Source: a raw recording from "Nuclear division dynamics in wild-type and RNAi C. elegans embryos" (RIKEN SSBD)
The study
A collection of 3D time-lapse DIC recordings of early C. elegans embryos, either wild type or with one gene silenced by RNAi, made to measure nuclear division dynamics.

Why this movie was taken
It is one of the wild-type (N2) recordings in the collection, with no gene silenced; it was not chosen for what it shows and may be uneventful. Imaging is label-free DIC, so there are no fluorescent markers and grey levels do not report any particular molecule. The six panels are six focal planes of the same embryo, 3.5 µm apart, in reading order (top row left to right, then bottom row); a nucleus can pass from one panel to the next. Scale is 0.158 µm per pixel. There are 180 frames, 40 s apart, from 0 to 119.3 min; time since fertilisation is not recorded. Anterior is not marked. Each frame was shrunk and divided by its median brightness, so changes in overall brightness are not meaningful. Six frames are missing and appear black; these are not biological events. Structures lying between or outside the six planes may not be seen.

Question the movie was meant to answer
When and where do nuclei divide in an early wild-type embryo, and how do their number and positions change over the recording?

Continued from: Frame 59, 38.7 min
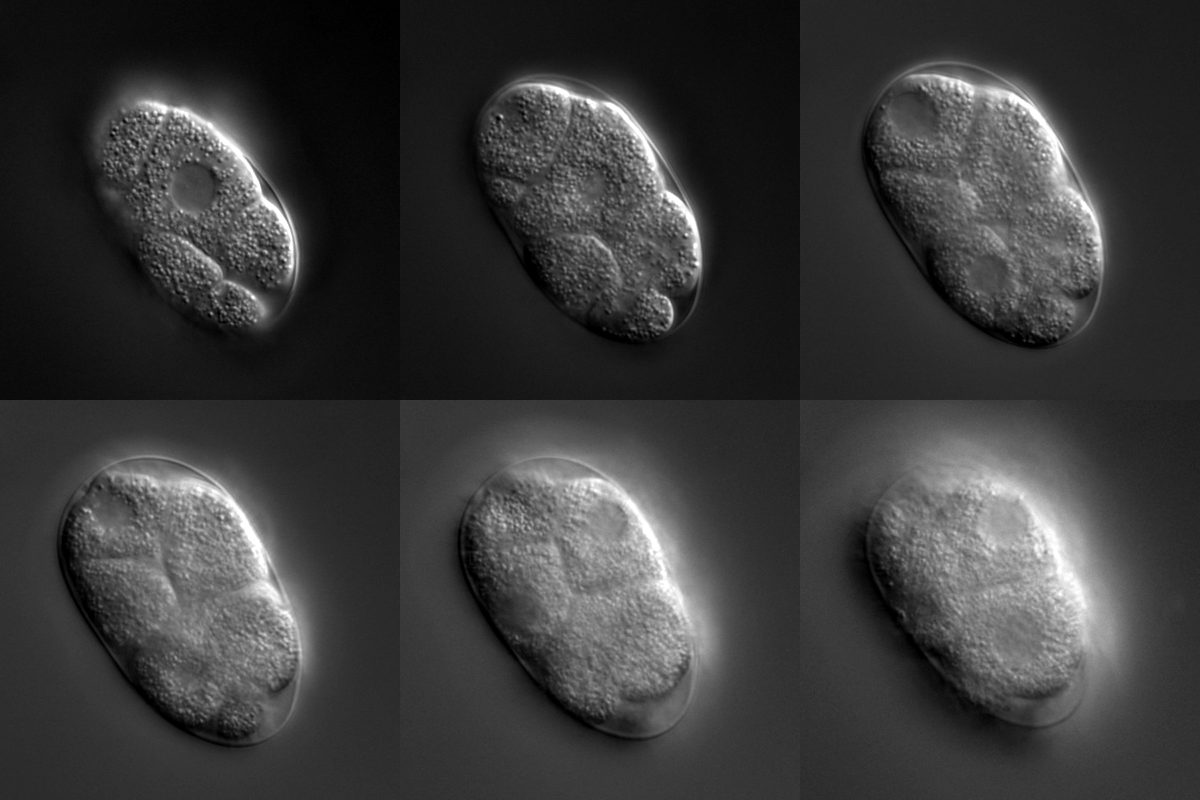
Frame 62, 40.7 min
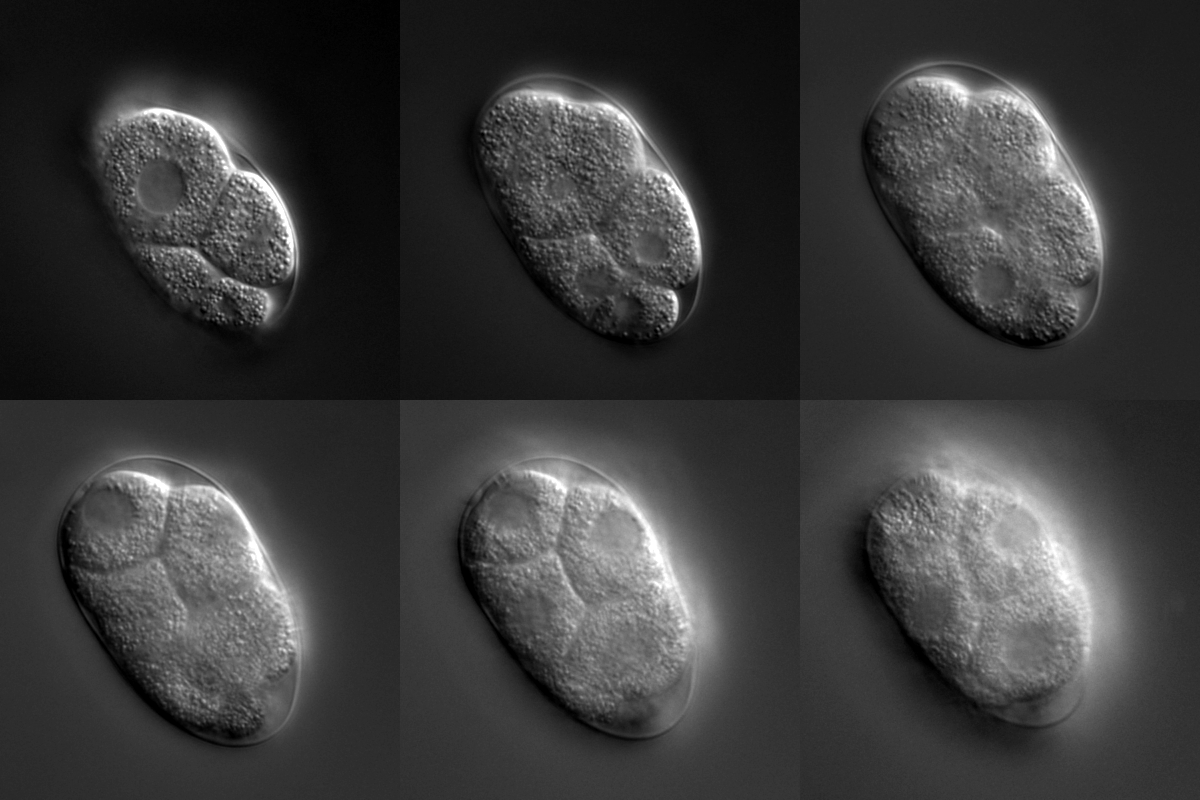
The embryo is now at eight cells, because P2's division has completed. The cleft that was still open to doubt at 38.7 min now separates two nucleated cells. A distinct nucleus appears in C by 40.0 min, and P3's smaller one is clear by 40.7 min, as envelopes reseal around the segregated chromosomes. This supports the C and P3 assignments and an unequal germline division.

Meanwhile the left side is rearranging. ABpl's nucleus moves anteriorly and ventrally, and its cytoplasm spreads over the shallow anterior region that ABal occupied. ABal sinks: its nucleus fades from the third plane and becomes large and crisp in the fourth and fifth. E's nucleus does not sink with it, arguing against simple whole-embryo rolling. In other work, ABpl migrates this way during chiral morphogenesis, driven by actomyosin and protrusions; that is probably happening here, with some rolling possible. A sharp ABpl–C boundary appears as the cells tighten together.

The AB-lineage nuclei remain intact, so their next mitoses have not visibly begun.

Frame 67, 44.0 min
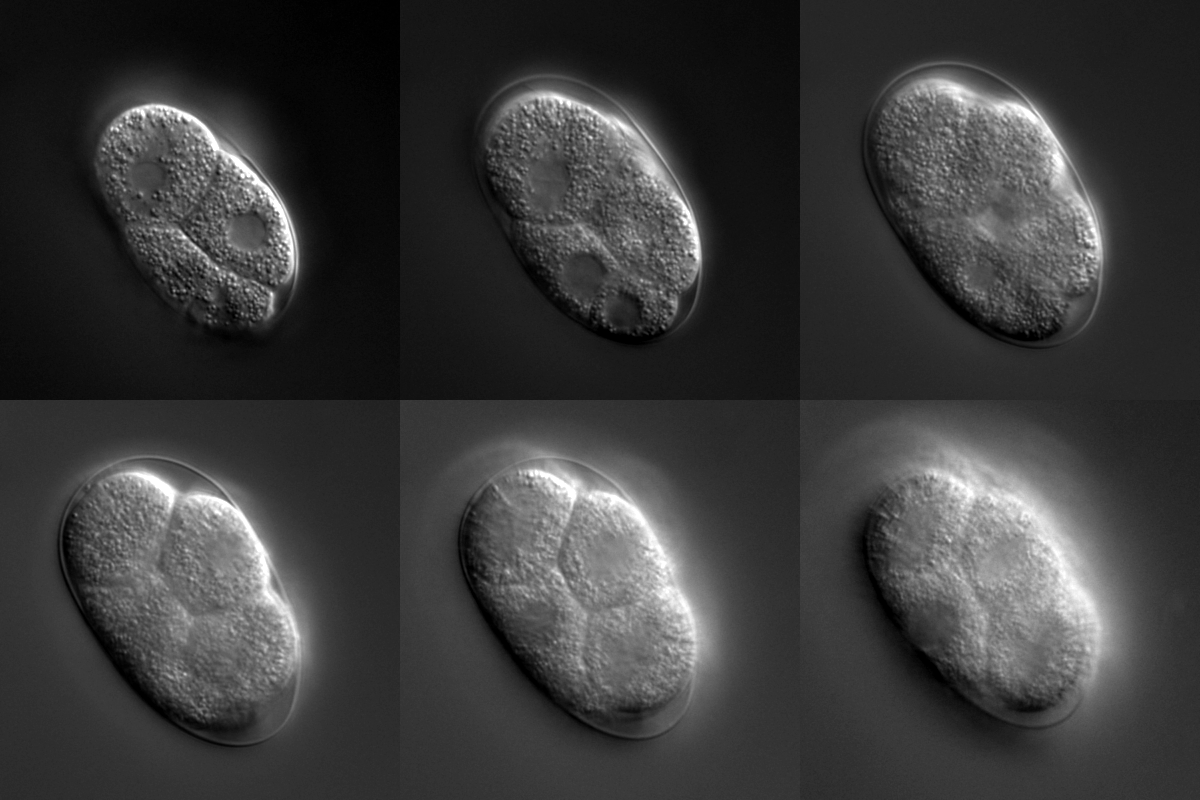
The four AB granddaughters are entering mitosis almost together, while E, MS, C and P3 remain in interphase. ABal's nucleus is crisp at 42.0 min but has lost its outline by 43.3 min. ABpr softens over a similar period, ABar between 42.7 and 43.3 min, and ABpl by 44.0 min, leaving granule-poor zones where envelopes have probably broken down. Depth shifts make the exact order uncertain. A faint line across ABpl's clear zone may be aligned chromosomes. ABal and ABar look rounder, with a sharper cleft, as expected when cortical tension rises in mitosis; no furrow shows yet.

By contrast, E, C and P3 keep distinct nuclei, and MS's deep nucleus persists, fitting their later birth and lineage-specific cycle lengths.

ABpl's nuclear zone sinks while C's nucleus rises toward the left surface and E's also becomes clearer at a shallower level. The ABpl–C boundary moves anteriorly. C is probably spreading behind migrating ABpl, although these opposite depth shifts could also include some tilting of the embryo.

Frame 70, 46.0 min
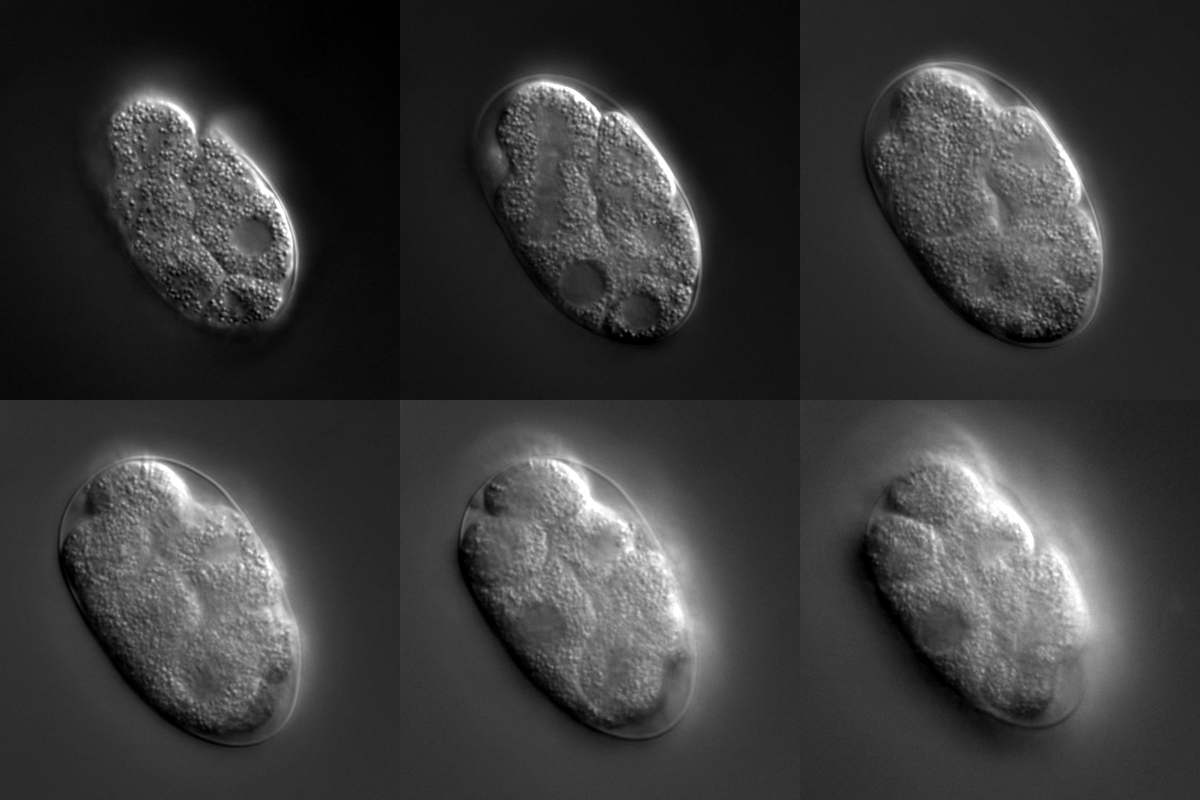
The four AB granddaughters have moved from early mitosis into anaphase and cytokinesis nearly together, taking the embryo from eight cells toward twelve. ABpl shows this best: its clear zone lengthens roughly along the embryo's long axis by 44.7–45.3 min, and by 46.0 min its ventral cortex is notched beside the middle of that zone. Its spindle has probably separated the chromosomes, with actomyosin contracting near the midzone. The cleft between ABpl and C also deepens, probably as dividing ABpl rounds against its neighbour.

Deeper, the smooth outlines of ABal and ABar become lobed at 46.0 min, and a new boundary crosses ABal's region, so furrows are probably cutting there too. ABpr's clear area spreads and shifts posteriorly, consistent with anaphase, but its furrow is less certain. Overlapping cells prevent me from confirming twelve separate daughters.

C, E, P3 and MS still have distinct nuclei, so they remain in interphase or early prophase. AB-lineage synchrony and its lead over the other lineages therefore persist.

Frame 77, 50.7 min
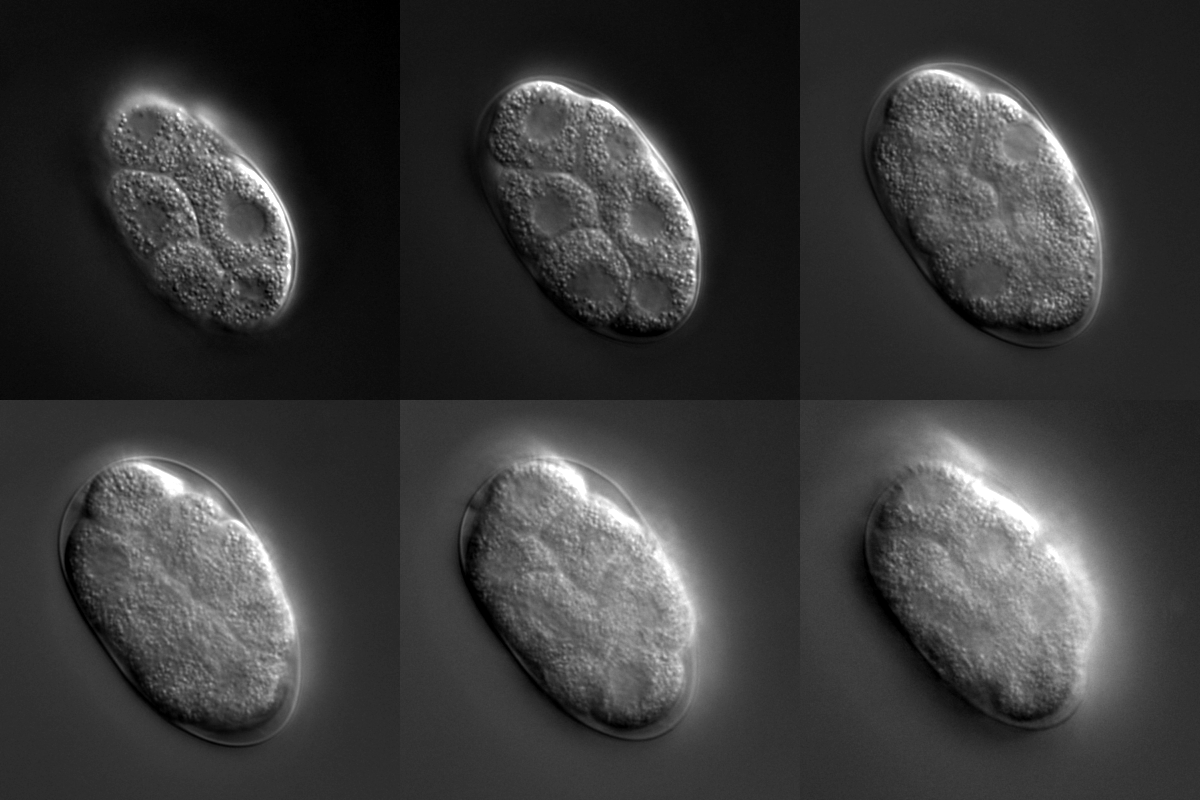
The embryo has very probably completed the third AB-lineage round, which gives eight AB cells, and reached twelve cells in all, while MS has begun the next division. ABpl's ventral notch deepens at 46.7 min, and by 47.3–48.0 min a boundary separates an anterior daughter from a posterior–ventral one, ABpla and ABplp. Their soft granule-poor zones become distinct nuclei by about 50.0 min, as envelopes reseal and nuclear import resumes. A nucleus dorsally and another deep in the posterior probably belong to ABpr's daughters, supporting the furrow that was uncertain at 46.0 min. Fainter anterior nuclei fit ABal and ABar daughters, but overlap prevents a full count.

MS's deep nucleus is crisp through 48.0 min, softens by 49.3 min and has lost its outline by 50.7 min, so its envelope has probably broken down; a depth shift could contribute. E, C and P3 keep distinct nuclei. MS thus leads its sister E, as expected from their different cell-cycle lengths.

Surface clefts between ABpl's daughters and their neighbours become shallower as cortical tension probably falls and contacts widen after cytokinesis.

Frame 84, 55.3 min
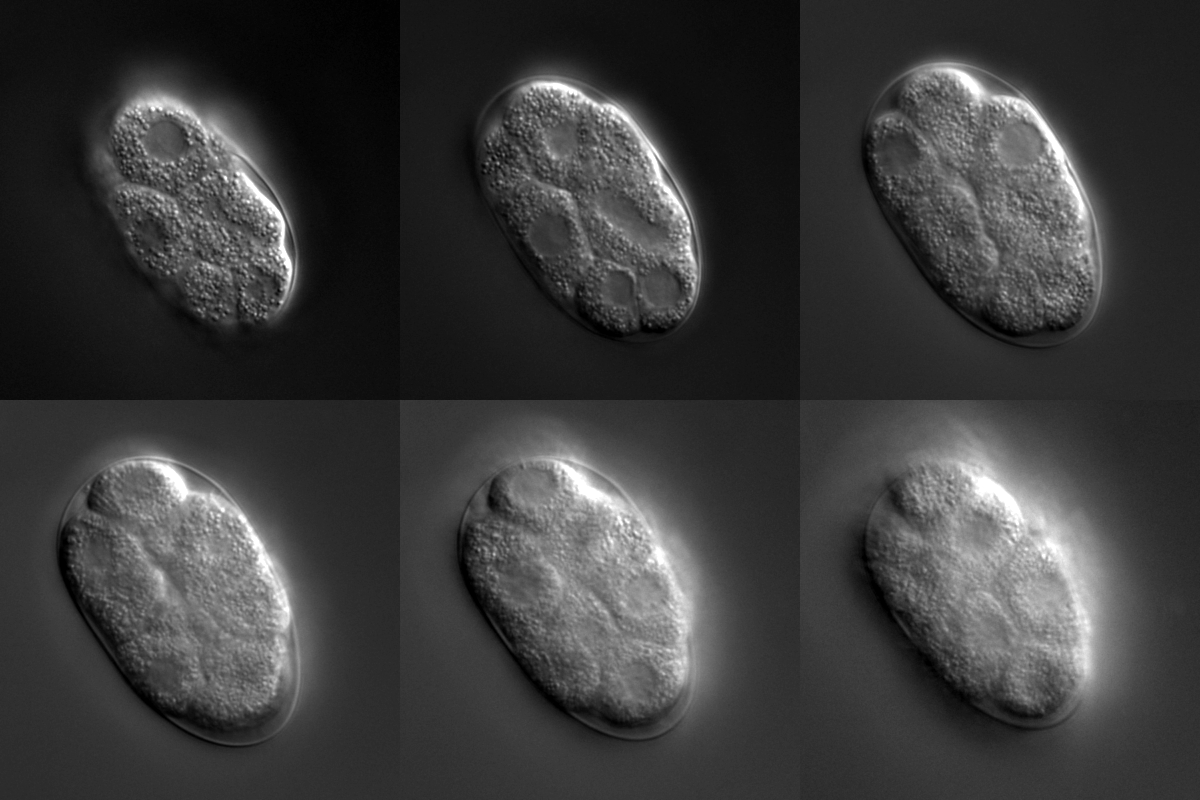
The E–MS–C part of the lineage is taking its turn to divide, while P3 and the visible AB-lineage nuclei remain intact. C gives the clearest evidence: its nucleus is crisp through 52.0 min, irregular by 53.3–54.0 min, and by 55.3 min only an elongated clear zone lies along the long axis. C's envelope has probably broken down and its spindle formed, near anaphase; no clear furrow crosses it. The dorsal C–P3 cleft deepens from 52.0 min, probably as C's cortex stiffens and rounds.

E has probably divided just before C. Its broad nuclear zone softens by 52.0 min, new boundaries cut the posterior by 53.3 min, and a smaller, crisp nucleus stands beside P3 by 55.3 min, with a soft one deeper. Tilting could contribute, so Ea and Ep are provisional. New deep boundaries and nuclei also suggest that MS has divided, though overlap prevents naming its daughters.

P3's enlarged, intact nucleus fits the germline's slower cycle. ABpla's nucleus is rising toward the left surface and clearing, consistent with interphase growth and cell repositioning.

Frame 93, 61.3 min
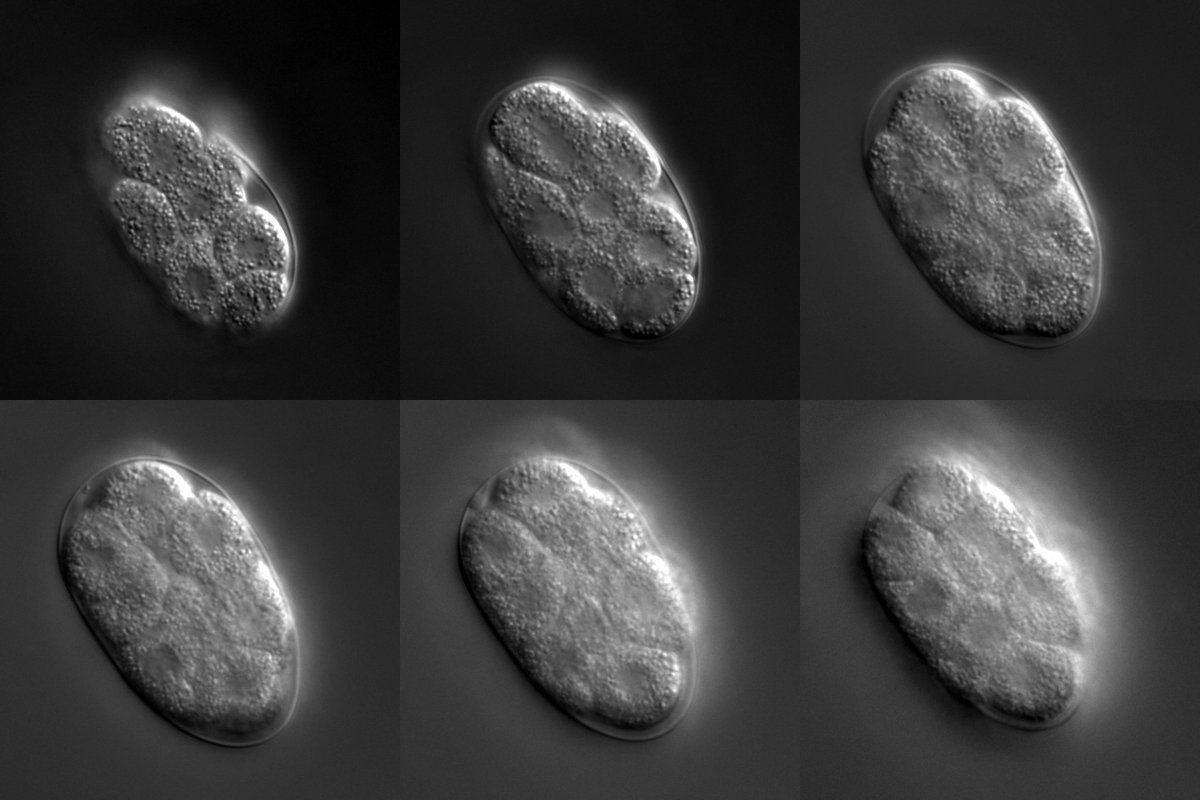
The embryo has completed C's division and begun the next AB-lineage mitosis, probably moving from about 15 cells toward 23. C's elongated clear zone is crossed by a curved boundary by 57.3 min. Small nuclei then emerge on both sides by 58.7–59.3 min, giving a probable anterior Ca and posterior Cp. Their nuclei are still distinct at 61.3 min, consistent with resealed envelopes and a new interphase.

ABpla and the other visible AB-lineage cells finish interphase together: their nuclei are large and crisp through 60.0 min, but by 61.3 min most, on both the left and right sides, are soft clear zones. Near-simultaneous changes across several planes favour envelope breakdown over a depth shift. ABpla's zone lengthens, so its spindle may be forming, and sharper surface clefts fit mitotic rounding; no new AB furrow is certain.

The probable E daughter beside P3 keeps its nucleus, as expected from the longer E cycle. P3's nucleus softens from 60.0 min, so it may also be entering mitosis.

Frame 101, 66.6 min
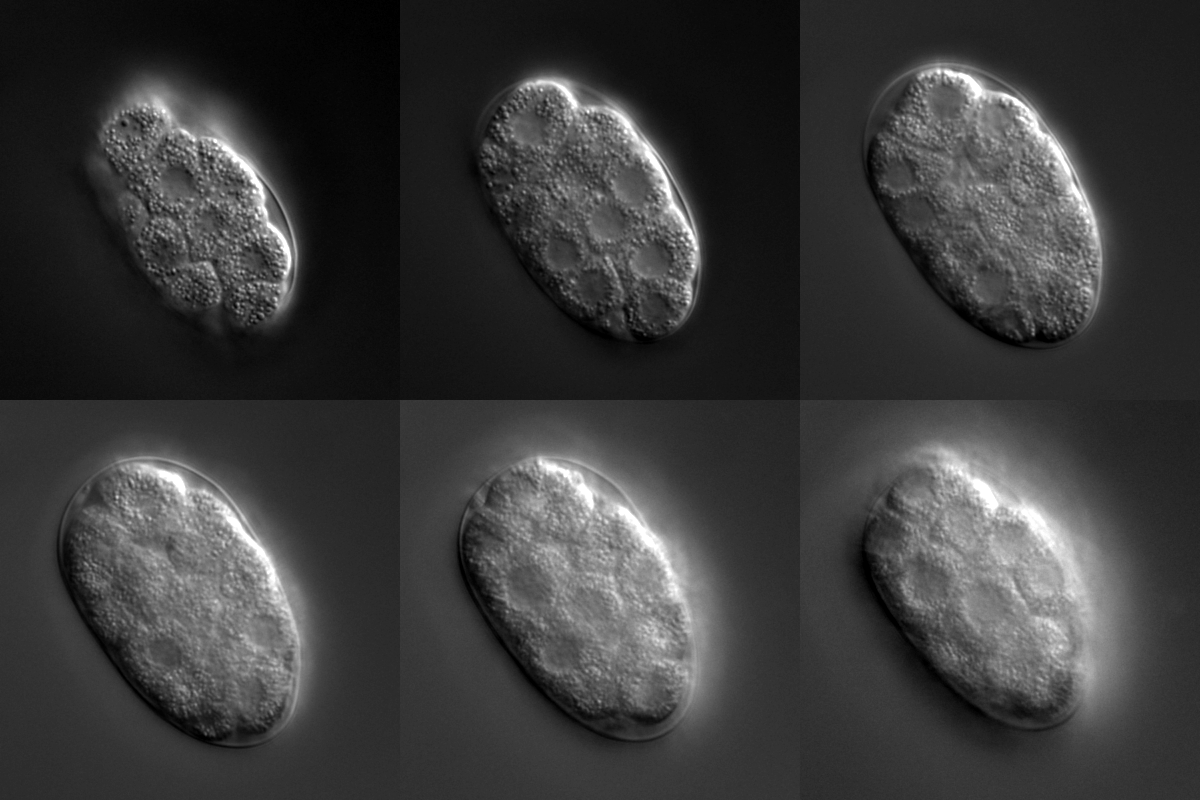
The embryo has carried the AB lineage through its fourth division round, to sixteen AB cells, and into interphase, probably reaching 23–24 cells. The soft mitotic zones at 61.3 min give way to smaller, rounded surface lobes with sharp clefts by 62.0–63.3 min, as cytokinesis partitions these cells. Nuclear discs begin to return around 64.0–64.6 min and are distinct across several planes by 66.0–66.6 min, so envelopes have resealed and import is swelling the nuclei. Overlap prevents a complete count.

P3 has probably divided too, into D and P4: a thin boundary appears posteriorly by 63.3 min and persists, and a small nucleus emerges at the posterior tip by 66.0 min. This supports the mitotic entry suspected earlier, although tilting could contribute and the daughters cannot be named securely.

Two deep ventral nuclei, probably those of the MS daughters, persist and enlarge throughout, while the probable E and C daughters also retain nuclei. These lineages thus remained in interphase as AB divided. The surface clefts then relax as neighbours broaden their contacts.

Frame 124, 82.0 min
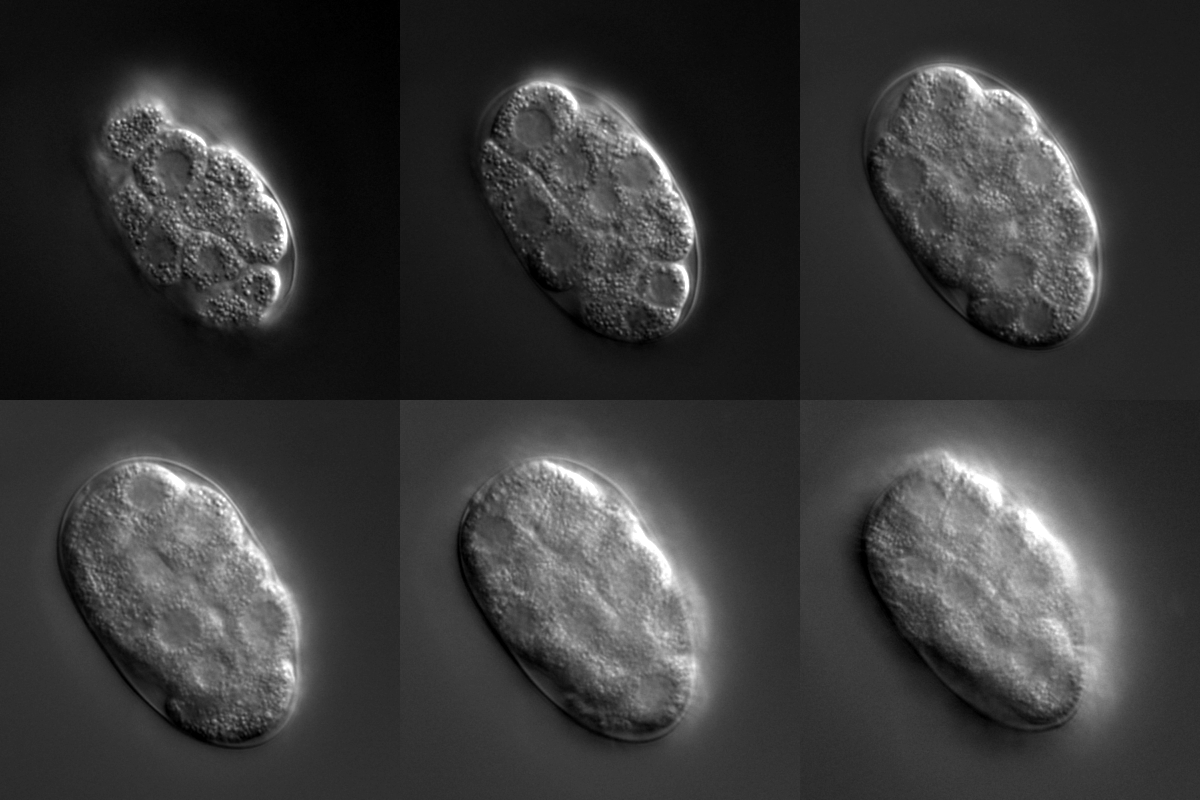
The embryo is now on staggered lineage clocks, and gastrulation has probably begun. The visible AB-lineage cells stay in interphase, with large, crisp nuclei at 82.0 min. About 20 minutes have passed since their last envelope breakdown, versus about 17 and 14 for the preceding rounds, so their cycle is lengthening.

The two deep nuclei assigned to MS daughters lose their outlines by about 72.0 min, and new boundaries cross that area by 82.0 min. They have probably divided, although sinking could contribute. The two cells assigned as Ca and Cp then divide together: their neighbouring nuclei are crisp at 75.3 min, become two parallel clear zones stretched along the long axis by 78.0 min, as expected of spindles, and give way to new boundaries and a small nucleated dorsal lobe by 79.3–80.0 min. The C clock is thus about 22 minutes, slower than AB's latest cycle.

A probable E daughter's nucleus moves inward from the ventral side, and a notch opens at the nearby posterior–ventral surface. This fits Ea/Ep ingression, which in other work begins at the 26-cell stage (PMC10081768) and is driven by apical myosin constriction as neighbours, including MS descendants, cover the gap; tilting could mimic some of it. Two posterior nuclei fit D and P4.

